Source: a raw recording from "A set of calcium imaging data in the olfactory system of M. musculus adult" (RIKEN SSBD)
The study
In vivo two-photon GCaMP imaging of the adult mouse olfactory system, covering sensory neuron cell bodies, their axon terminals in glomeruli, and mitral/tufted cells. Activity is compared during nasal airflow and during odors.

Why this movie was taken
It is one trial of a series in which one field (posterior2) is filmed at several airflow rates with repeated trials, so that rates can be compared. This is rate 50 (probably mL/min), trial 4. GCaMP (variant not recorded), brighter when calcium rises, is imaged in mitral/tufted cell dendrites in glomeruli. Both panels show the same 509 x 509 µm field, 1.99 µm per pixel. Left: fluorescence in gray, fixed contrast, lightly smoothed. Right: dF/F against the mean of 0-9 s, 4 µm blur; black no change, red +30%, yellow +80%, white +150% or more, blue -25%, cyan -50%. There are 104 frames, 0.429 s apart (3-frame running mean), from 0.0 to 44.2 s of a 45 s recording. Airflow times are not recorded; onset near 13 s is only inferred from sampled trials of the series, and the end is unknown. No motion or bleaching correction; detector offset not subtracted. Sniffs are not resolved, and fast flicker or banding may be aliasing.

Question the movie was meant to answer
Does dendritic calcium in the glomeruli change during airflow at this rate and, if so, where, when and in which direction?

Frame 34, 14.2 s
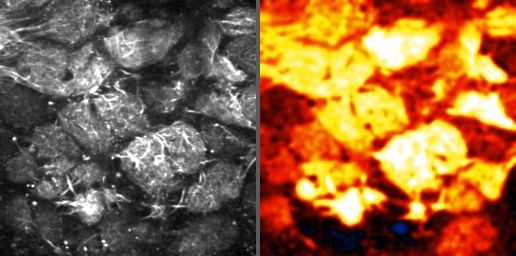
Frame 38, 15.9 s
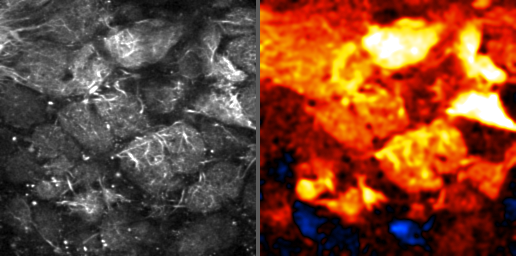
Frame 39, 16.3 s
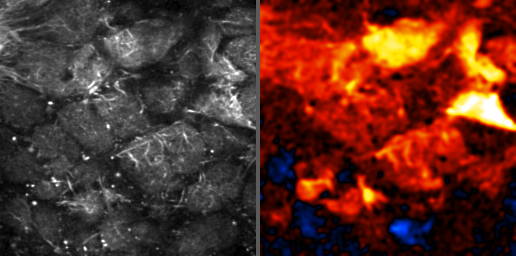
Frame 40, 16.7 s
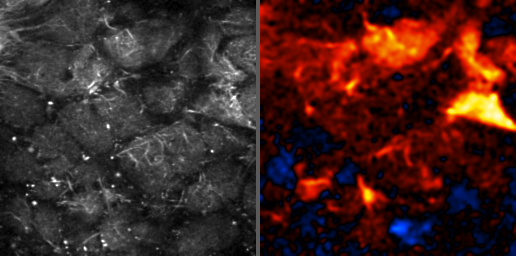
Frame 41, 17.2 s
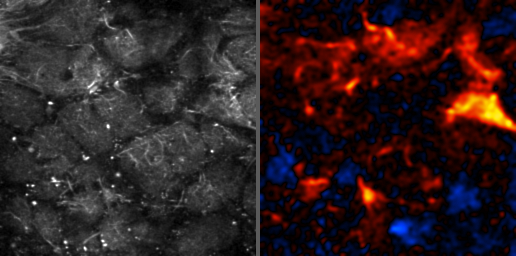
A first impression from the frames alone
One glomerulus is suppressed at onset, climbs to a plateau, then takes a second, larger step near the probable end of airflow. Seen: the tuft dips about 10% below baseline while its neighbours are at peak. It crosses baseline near 17-18 s, holds about 30-40%, steps to about 85-100% near 24.5-24.9 s and takes about 10 s to drain, always within one border. Earlier notes report the same sequence in three other trials at this rate, with the plateau weak or absent at higher flow and only the second step kept. Inference: the first rise would be release from inhibition or late drive that stronger flow prevents, and the second an off-response (rebound, disinhibition, or sensory input evoked by the flow change). A tuft carrying flow strength in its plateau and flow ending in its step is not predicted by a simple mechanosensory drive.

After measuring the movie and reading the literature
A glomerulus that answers when airflow stops
In one mouse, one small patch of smell-circuit dendrites rises partway during a gentle air stream but not during stronger ones, and in all six recordings examined gives its biggest response about ten seconds after the stream begins, when the stream has probably just stopped.

What could not be tested comes first. Airflow duration was apparently the same in every movie, valve times are not recorded, each rate above 50 is one trial, and neither sensory terminals nor inhibition were imaged. What follows describes one glomerulus in one field.

Most glomeruli here light up when nasal air begins near 13 s. This small one at lower left does not. In 6 of 6 movies it gives its largest response about ten seconds later, starting at 23.1-24.0 s. In 3 of 3 trials at the gentlest flow it first climbs to a plateau; in 0 of 3 at stronger flow does it do so, and at 200 and 300 it stays below baseline. Regions drawn from two other movies, absolute units and different black levels all keep this order. Drift is below one pixel and no target pixel is clipped at the peak. Averaging, scaling and choice of region did not produce it; absolute amplitudes remain uncertain by about twofold.

One part of the first reader's account weakens. The early dip at rate 50 is only 1.2-2.5 baseline SD with an independent region, though 3.5-4.5 SD at higher flow. It also comes a second after the neighbours' peak.

Driven areas behave oppositely to the plateau: their late activity grows with flow and collapses at 23.3-23.6 s in the two movies where this can be timed, which suggests that flow stops then. I therefore read the late rise as an off-response, and the plateau as an excitation that stronger flow prevents, perhaps by inhibition. Both causes are inferred.

Release from the driven neighbours cannot be the whole story. At rate 50 they do not fall at offset in 3 of 3 trials, and the target's surround mostly rises. Local or intrinsic rebound, unseen glomeruli, or nasal input evoked by the flow change remain open.

Measurements against a neat story: the step is not constant (0.92-1.15; 0.095-0.139 absolute in a fixed window). A second area at (225,118) shares the fading plateau, but its step grows with flow. Three other areas have steps that shrink. So the pattern is not a general rule, and the target is not unique in responding late.

The nearest paper opened, PMC13066794, reports off-responses and rebound after suppression in the same dendrites for odors. Airflow as the stimulus and the plateau confined to low flow are what is left. The probable source paper could not be read, and its Figure 1E may show this field. I call it a new case of a known kind. Varying flow duration and imaging sensory terminals would decide the cause.

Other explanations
1. Off-input from the nose (sensory neurons excited by the pressure or flow change, or by odor or CO2 building up in still air): about 40%. For: the step occurs at 50 with no fall in driven areas (3 of 3), and the surround rises too. Against: nothing direct; no sensory-terminal movie of this field.
2. Delayed response on a clock from onset: about 15%. For: one apparent duration only; start of step varies by just 0.9 s (23.1-24.0 s), about two frames after a 3-frame mean. Against: it shifts later at 200 and 300 while global onset is slightly earlier, and follows collapse of driven areas in 2 of 2 measurable movies.
3. Trace odor whose uptake depends on flow, for the plateau: about 20%. Against: does not by itself give suppression at 200 and 300.
4. Motion, clipping, scatter, averaging or dF/F scaling: below 3% for plateau and step; about 40% for the small dip at rate 50.
5. Session drift or unknown trial order making the plateau difference: about 15%. Higher rates are n = 1 each; target baseline differs little, 0.123-0.138.

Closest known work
NEAREST: PMC13066794 (passages opened): two-photon imaging of mouse mitral/tufted glomerular dendrites; off-responses anticorrelated with on-responses, and rebound excitation of glomeruli suppressed during odor, suggested to be release of inhibition. Same: compartment, off-rise after suppression. Differs: odor. Left as new: airflow as the stimulus, the plateau present only at the lowest flow, and the off-step without a fall of driven neighbours at rate 50.
PMC3578271 (passages opened): off-responses in juxtaglomerular cells and in 2% of responding glomerular regions; latency follows odor duration. Differs: odor, no flow series.
PMC8691435 (passages opened): honeybee antennal lobe; clean-air flow excites some glomeruli in proportion to flow and inhibits others without significant dependence on flow. Differs: insect; no plateau with off-step in passages read.
PMC3027679 (passages opened): rat mitral/tufted activity changes with nasal flow rate. Differs: electrode recording; no off-step in passages read.
PMC13116878 (passages opened): airflow shapes basal glomerular activity.
PMC11908152 (not opened, abstract only): non-monotonic odor concentration responses.

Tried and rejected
- Drift, clipping, repeated frames in the main movie: rejected. The 3-frame mean blurs edges by about 0.4 s but cannot make a step of 1-2 s rise lasting 10 s. The dF/F division is not the cause: absolute units give the same plateau order and step.
- Region chosen on its own response: repeated with regions from two other movies, same result.
- Fixed-size off-step: withdrawn; it varies by about 1.3-fold (peak) to 1.5-fold (fixed window), and does not hold in other areas.
- Onset dip at rate 50: withdrawn as a firm finding.
- Release from driven neighbours as sole cause: not supported at rate 50.
- Slow indicator decay as cause of the tail: unlikely; driven areas decay with tau 0.6-0.7 s against 4.0-4.8 s.
- Uniqueness of the glomerulus: rejected.
- A deconvolved drive was plotted but not used.

